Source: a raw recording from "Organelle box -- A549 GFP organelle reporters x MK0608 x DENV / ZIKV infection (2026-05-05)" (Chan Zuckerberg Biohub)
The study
Live A549 human lung adenocarcinoma cells carry one GFP organelle marker and one mCherry virus reporter. Wells combine MK-0608, a chemical inhibitor of viral genome replication, or its solvent DMSO with no infection, DENV or ZIKV. Each field is imaged in 3D every 6 h on a spinning-disk confocal.

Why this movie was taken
It is one of 16 fields of the uninfected well given 30 µM MK-0608; uninfected DMSO fields (well D2) are the vehicle comparison. Top left: GFP-G3BP1, a stress-granule marker. Top right: label-free phase, one plane. Bottom left: mCherry pAL40, a DENV infection sensor; from general knowledge, such sensors are anchored in the endoplasmic reticulum and move to the nucleus when the viral protease cuts them. Bottom right: merge, GFP green, mCherry magenta. Four frames at 0, 6, 12 and 18 h after the first; the time of drug addition is not given. 0.353 µm per pixel. GFP is a maximum projection that may not span the whole cell depth. Fluorescence is reduced in size, with fixed contrast and gamma 0.7; the brightest parts can saturate. Bleaching, drift and focus are uncorrected. Cells can move, divide or detach unseen between frames, and fields of one well may overlap.

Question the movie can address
How are G3BP1 and the sensor distributed in uninfected, drug-treated cells, and do they or the cells change over 18 h?

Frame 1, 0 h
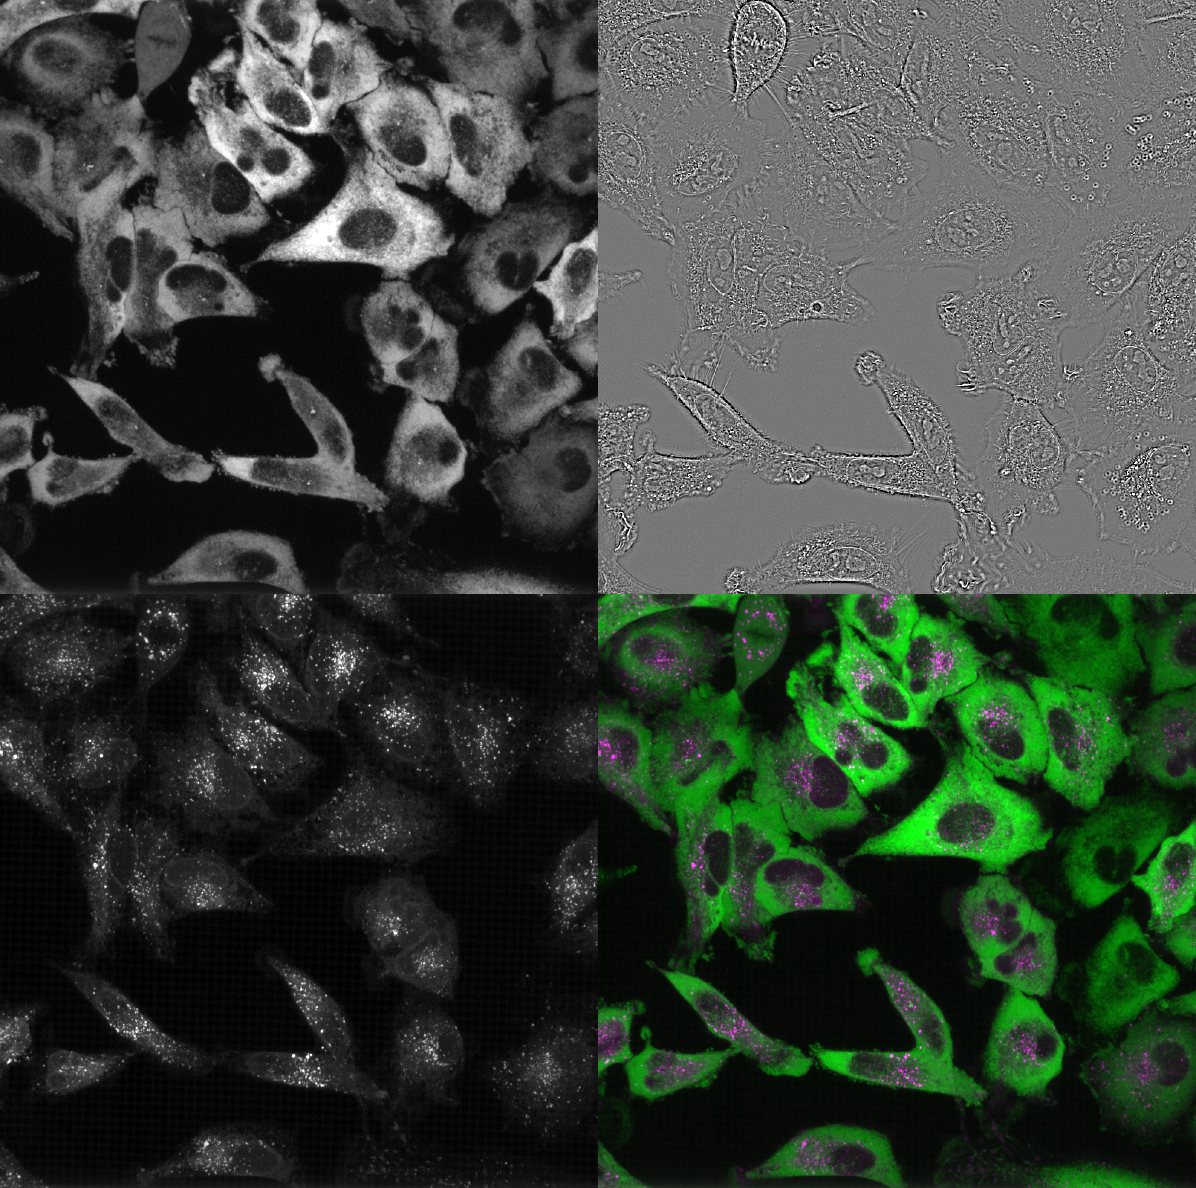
These are A549 lung adenocarcinoma cells spreading, migrating and dividing in a subconfluent layer. G3BP1 is an RNA-binding protein that normally stays dispersed in the cytosol. When stress halts translation and releases mRNA from polysomes, G3BP1 condenses with that RNA into stress granules [PMC10824102]. The sensor should stay on the ER unless dengue protease frees its mCherry to enter the nucleus, as in a similar published reporter [PMC9640912]. MK-0608 is known as a nucleoside analogue that blocks viral RNA synthesis. With no virus here, this well tests whether the drug alone stresses the cells or disturbs either reporter.

The cells look unstressed by this measure: G3BP1 fills the cytoplasm, leaves the nuclei dark and forms only sparse tiny spots, as in vehicle fields, though its level varies between cells, probably through unequal expression. The sensor gives a weak haze plus bright puncta, often clustered beside the nucleus. The haze over nuclei is no stronger than around them, as in vehicle, so nothing suggests cleavage. Several cells with ample G3BP1 carry almost no sensor and could not report infection. The puncta are probably mCherry persisting in lysosomes [PMC3931630], but aggregates are possible.

Most cells are flat and attached, and some are spindle-shaped at the open space. Several have lobed or multiple nuclei. One teardrop-shaped cell lacks a clear nucleus and excludes G3BP1 from a narrow central band, probably a metaphase plate, so division is apparently continuing.

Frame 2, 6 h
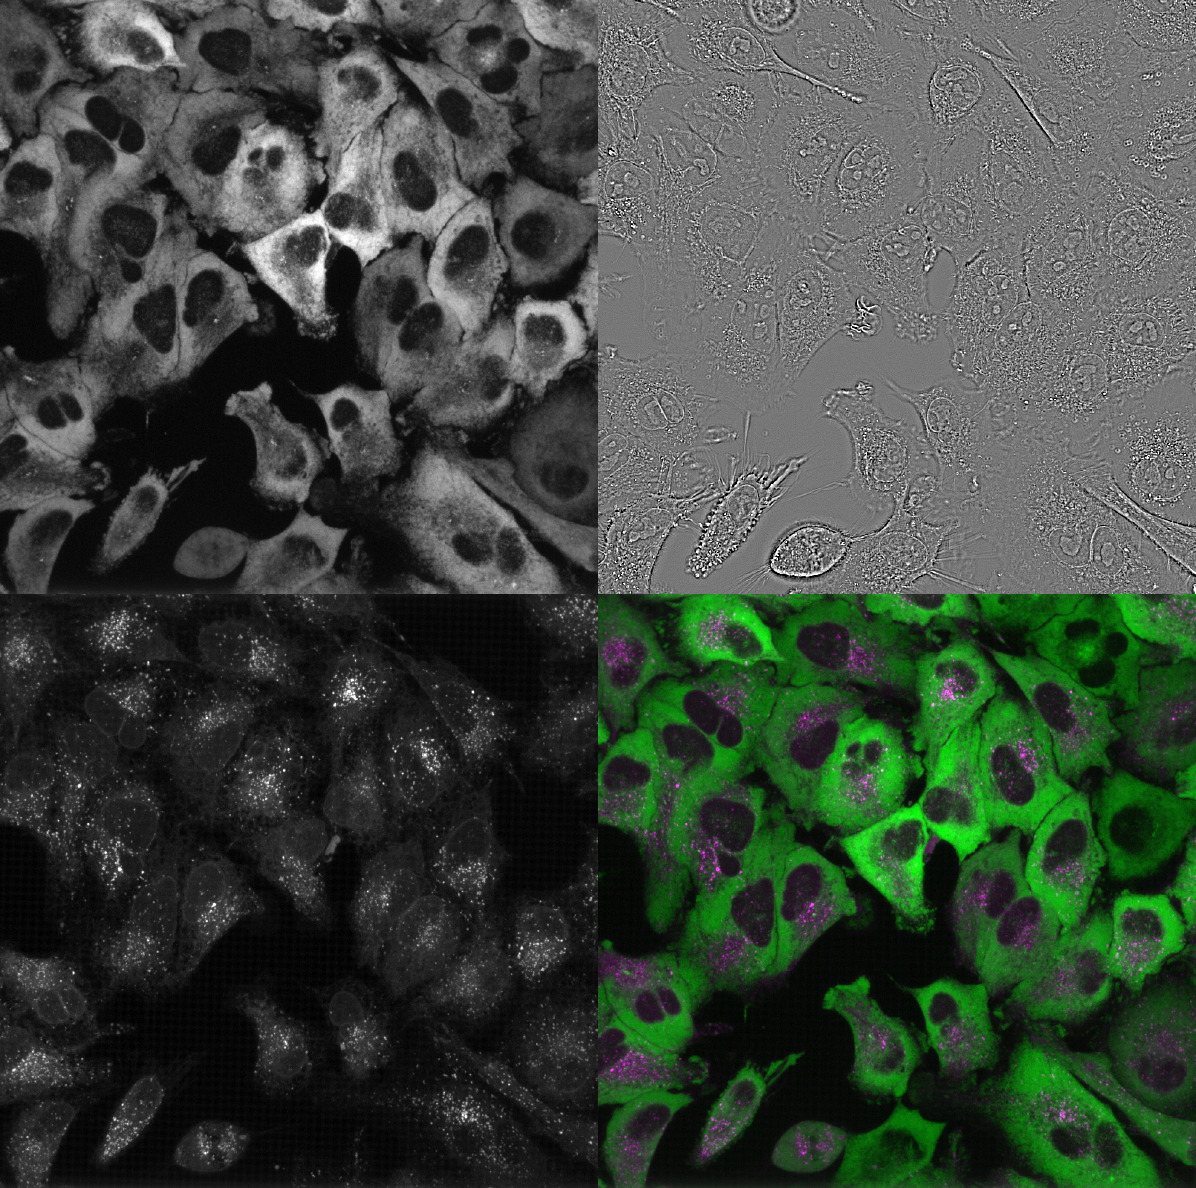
The cells have kept crawling and spreading, so those with G3BP1 now cover about three quarters of the field, up from about 60%. Neighbours meet along long, close borders, and several spindle-shaped cells have given way to broader ones. Part of the gain is immigration: a large binucleate cell, already binucleate just outside the lower edge at 0 h in an overlapping field, has crawled about 35 µm into view. Most other cells cannot be matched, so the share due to division is unknown. The teardrop cell's division was not caught. A different rounded, phase-bright cell at the open space lacks a nuclear void in G3BP1, and its sensor puncta lie in two masses either side of a narrow dark band, so it is probably in mitosis around a chromosome plate.

G3BP1 remains dispersed in the cytosol without obvious stress granules, so there is no sign of a lasting stress response, though a brief one between frames could be missed. The sensor keeps its perinuclear puncta and faintly outlines some nuclei, as expected for an ER protein that also occupies the nuclear envelope. The haze over nuclei still only matches that around them, giving no sign of cleavage. A cell with clustered nuclei and almost no sensor shows that silence of the sensor is compatible with strong G3BP1. Multinucleate or lobed cells occur in vehicle fields too, so the drug is not needed to make them.

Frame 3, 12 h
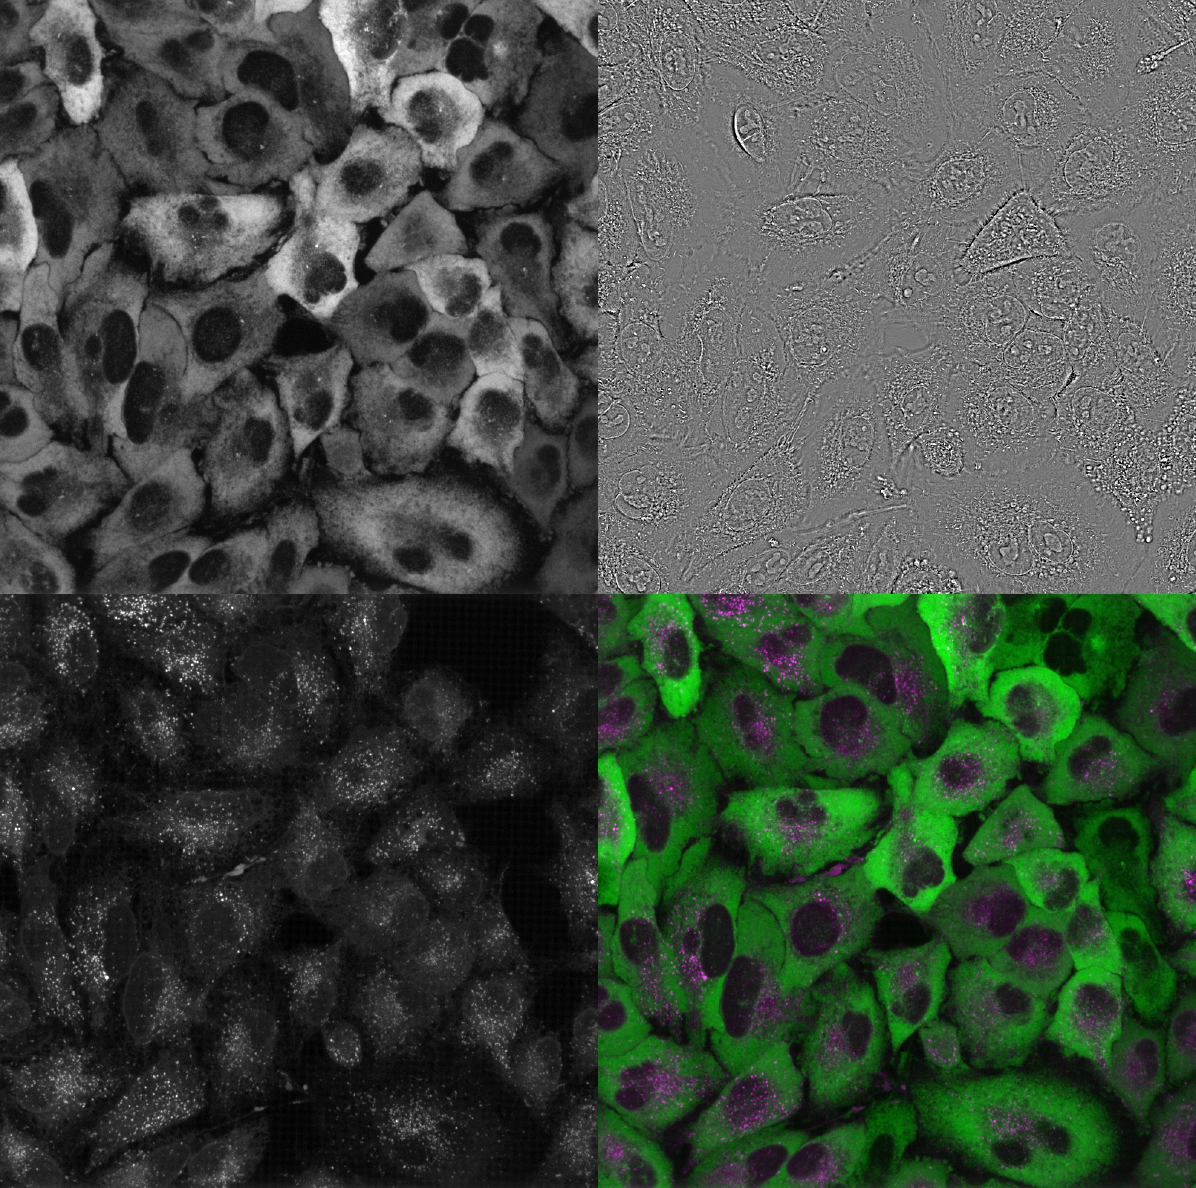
The cells have almost closed the open space, leaving a nearly continuous sheet with a few small gaps. They did this by crawling, spreading and probably dividing, and vehicle-treated cells close their gaps to a similar extent. The rounded cell seen at 6 h cannot be traced to daughters. A triangular cell with a sharp phase border and only a faint, irregular nuclear void may be entering mitosis, or may just be thick. One small rounded, granular cell also lacks a clear void. A patch of phase beads overlies pointed cells that remain spread, keep clear nuclei and hold dispersed G3BP1, so the beads are surface blebs or debris rather than evidence that these cells have died.

Some multinucleate cells can be matched across the interval, including the large binucleate one, and they stay attached and spread, so this state is tolerated for hours. A cell with clustered nuclei still carries almost no visible sensor, as at 6 h, so its lack is stable.

G3BP1 remains dispersed without large granules, although its average level has slipped about 16% since 0 h, against 7 to 11% in three vehicle fields. Bleaching, focus or flattening could explain this as well as reduced protein. Sensor puncta are as densely packed but fainter, with about a fifth less signal per cell area than at 0 h. Nuclei hold no more than the surrounding haze, again giving no sign of cleavage.

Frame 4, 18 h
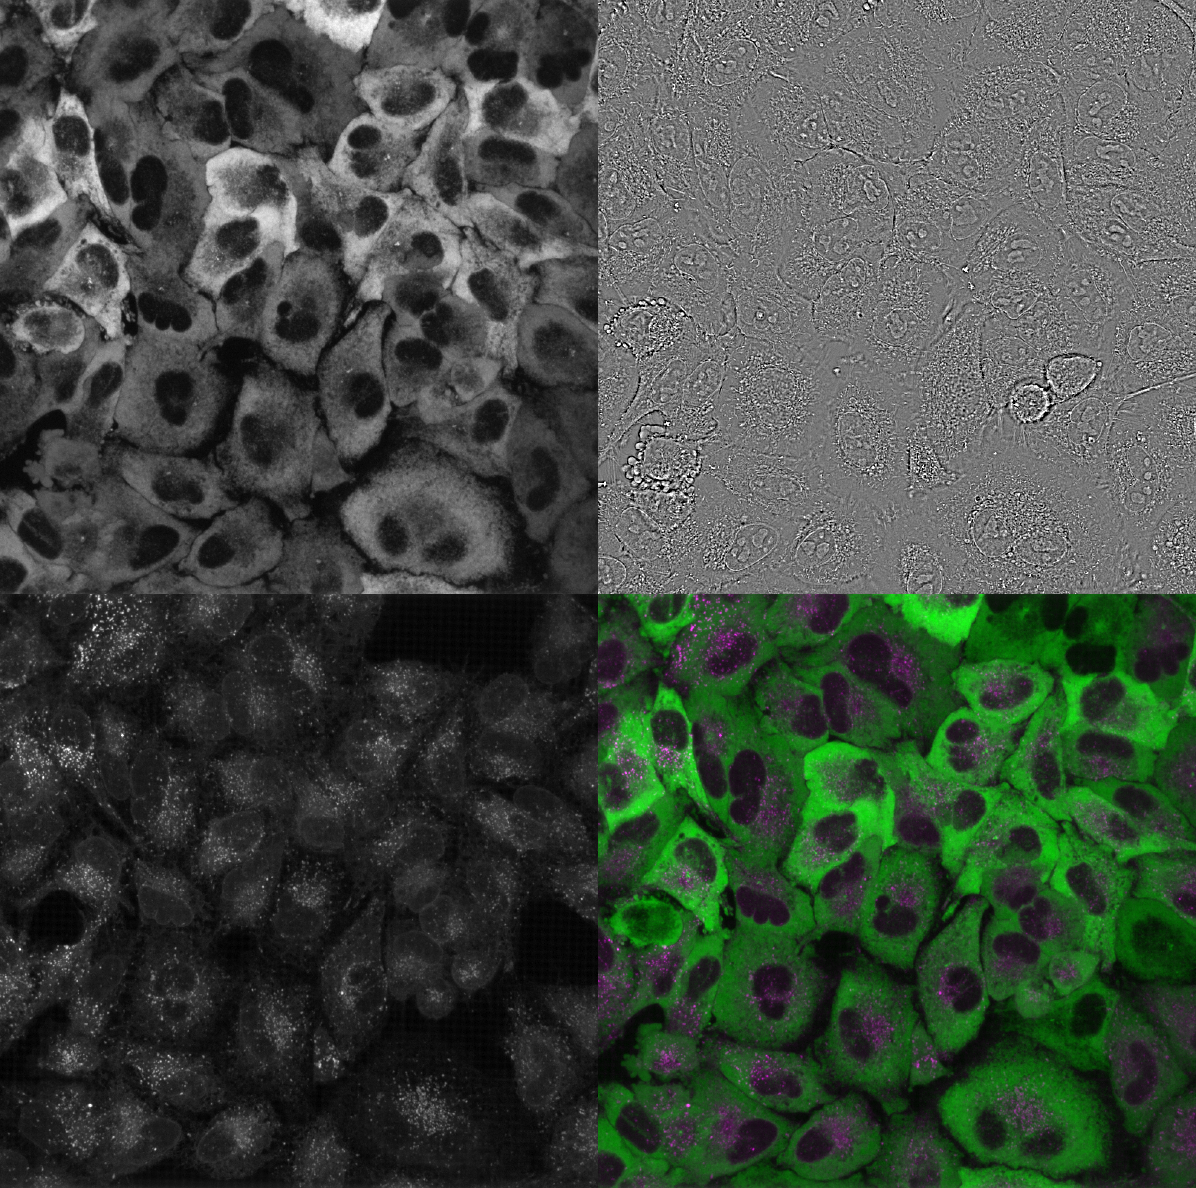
The cells have gained little further ground and are now packing more tightly: cover stays near 87%, and a rough count gives about 60 cells against about 35 at 0 h. Two small rounded, phase-sharp cells touch amid their neighbours, perhaps daughters just after division, although one is granular and could be dying; neither can be traced to the earlier triangular cell. One cell has a ragged G3BP1 edge and a cluster of phase-sharp blebs, suggesting apoptosis. Another nearby has drawn into an oval with a beaded margin and carries almost no sensor. The bead patch has cleared, and a bilobed-nucleus cell beneath it is still spread, so that cell survived. Such isolated cases cannot be blamed on MK-0608.

The large binucleate cell remains spread, reinforcing that this state is tolerated. G3BP1 stays dispersed, with only sparse tiny spots like those seen before and in vehicle. Sensor puncta have lost about 28% of their signal per cell area since 0 h, while the diffuse haze has not fallen. Two other drug-well fields, one overlapping this one, lost 22 to 27%, and three vehicle fields 2 to 15%. Faster clearance of stored mCherry under drug is possible, but puncta also look slightly blurred here and there is one well of each. Nuclei show no mCherry accumulation above the haze. Across these four time points, neither reporter shows a lasting stress-granule or cleavage response.

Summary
A549 cells fill open space by crawling, spreading and dividing. G3BP1 should condense with released mRNA if stress stalls translation, and the sensor should send mCherry to the nucleus only if viral protease cuts it. Without virus, the movie asks whether MK-0608 alone triggers either change.

At 0 h the layer was open, with spindle-shaped cells along its gaps. Cells with G3BP1 covered about 60% of the field, then 75% at 6 h, 86% at 12 h and 87% at 18 h, when they were packing rather than spreading. At least one cell, large and binucleate, crawled in from outside by 6 h. Probable mitotic cells at 0 and 6 h and a possible daughter pair at 18 h suggest continued division, though none was followed through. A blebbing cell at 18 h was probably dying, whereas a cell under a bead patch at 12 h survived.

G3BP1 stayed cytosolic throughout. The sensor kept a weak haze, faint nuclear rims and perinuclear puncta, which dimmed gradually. Multinucleate cells persisted, including the binucleate one, followed from 0 to 18 h with the help of an overlapping field.

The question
The movie answers largely. All four frames show G3BP1 dispersed in the cytosol, excluded from nuclei, with only sparse tiny spots like those in vehicle; test spots about 1 µm wide and twice the local level would mostly have been detected. The haze over nuclei matches that around them at every time, as in three DMSO fields, so there is no sign of cleavage. A little nuclear mCherry could hide in that haze, since ER above and below the nucleus may add to it.

The cells do change: they crowd into a sheet, most clearly between 0 and 12 h, as DMSO cells also do, so the drug did not visibly stop gap closure. G3BP1 fell about 18% by 18 h, against 7 to 12% in DMSO. Sensor puncta lost about 28% of their signal per cell area, against 2 to 15% in DMSO. Focus, bleaching or well differences could explain both. Six-hour gaps could hide brief granules, and smaller ones could go unresolved. Rates of division, death and multinucleation were not measured, and the time of drug addition is unknown.

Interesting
1. Many cells have several or lobed nuclei yet stay spread. Failed cytokinesis, fusion or abnormal mitosis could produce them. DMSO fields contain them too, so the drug is not required, but their relative frequency is unknown. The state is clear, its cause unknown. Count nuclei in D2 and D3 with a DNA dye, and film divisions every few minutes.

2. Some cells with G3BP1 show almost no sensor from 0 h onward, including ones with clustered nuclei, and DMSO fields have them as well. They may descend from cells that silenced or lost the construct. Such cells could not report infection. I am confident of the unevenness, less of inheritance. Sort low-sensor cells, regrow them and measure construct DNA and mRNA.

3. Sensor puncta dim more in three drug-well fields, two of them overlapping, than in three DMSO fields that fill just as fully, so crowding alone explains it poorly. The haze does not fall, so uniform bleaching is not enough either. If the puncta are lysosomes holding resistant mCherry, the drug may alter supply or turnover. This is a moderate guess for lysosomes and weak for a drug effect, because there is one well of each and drug-well puncta blur slightly. Co-label LAMP1, repeat in several wells with matched focus and vary illumination to measure bleaching.

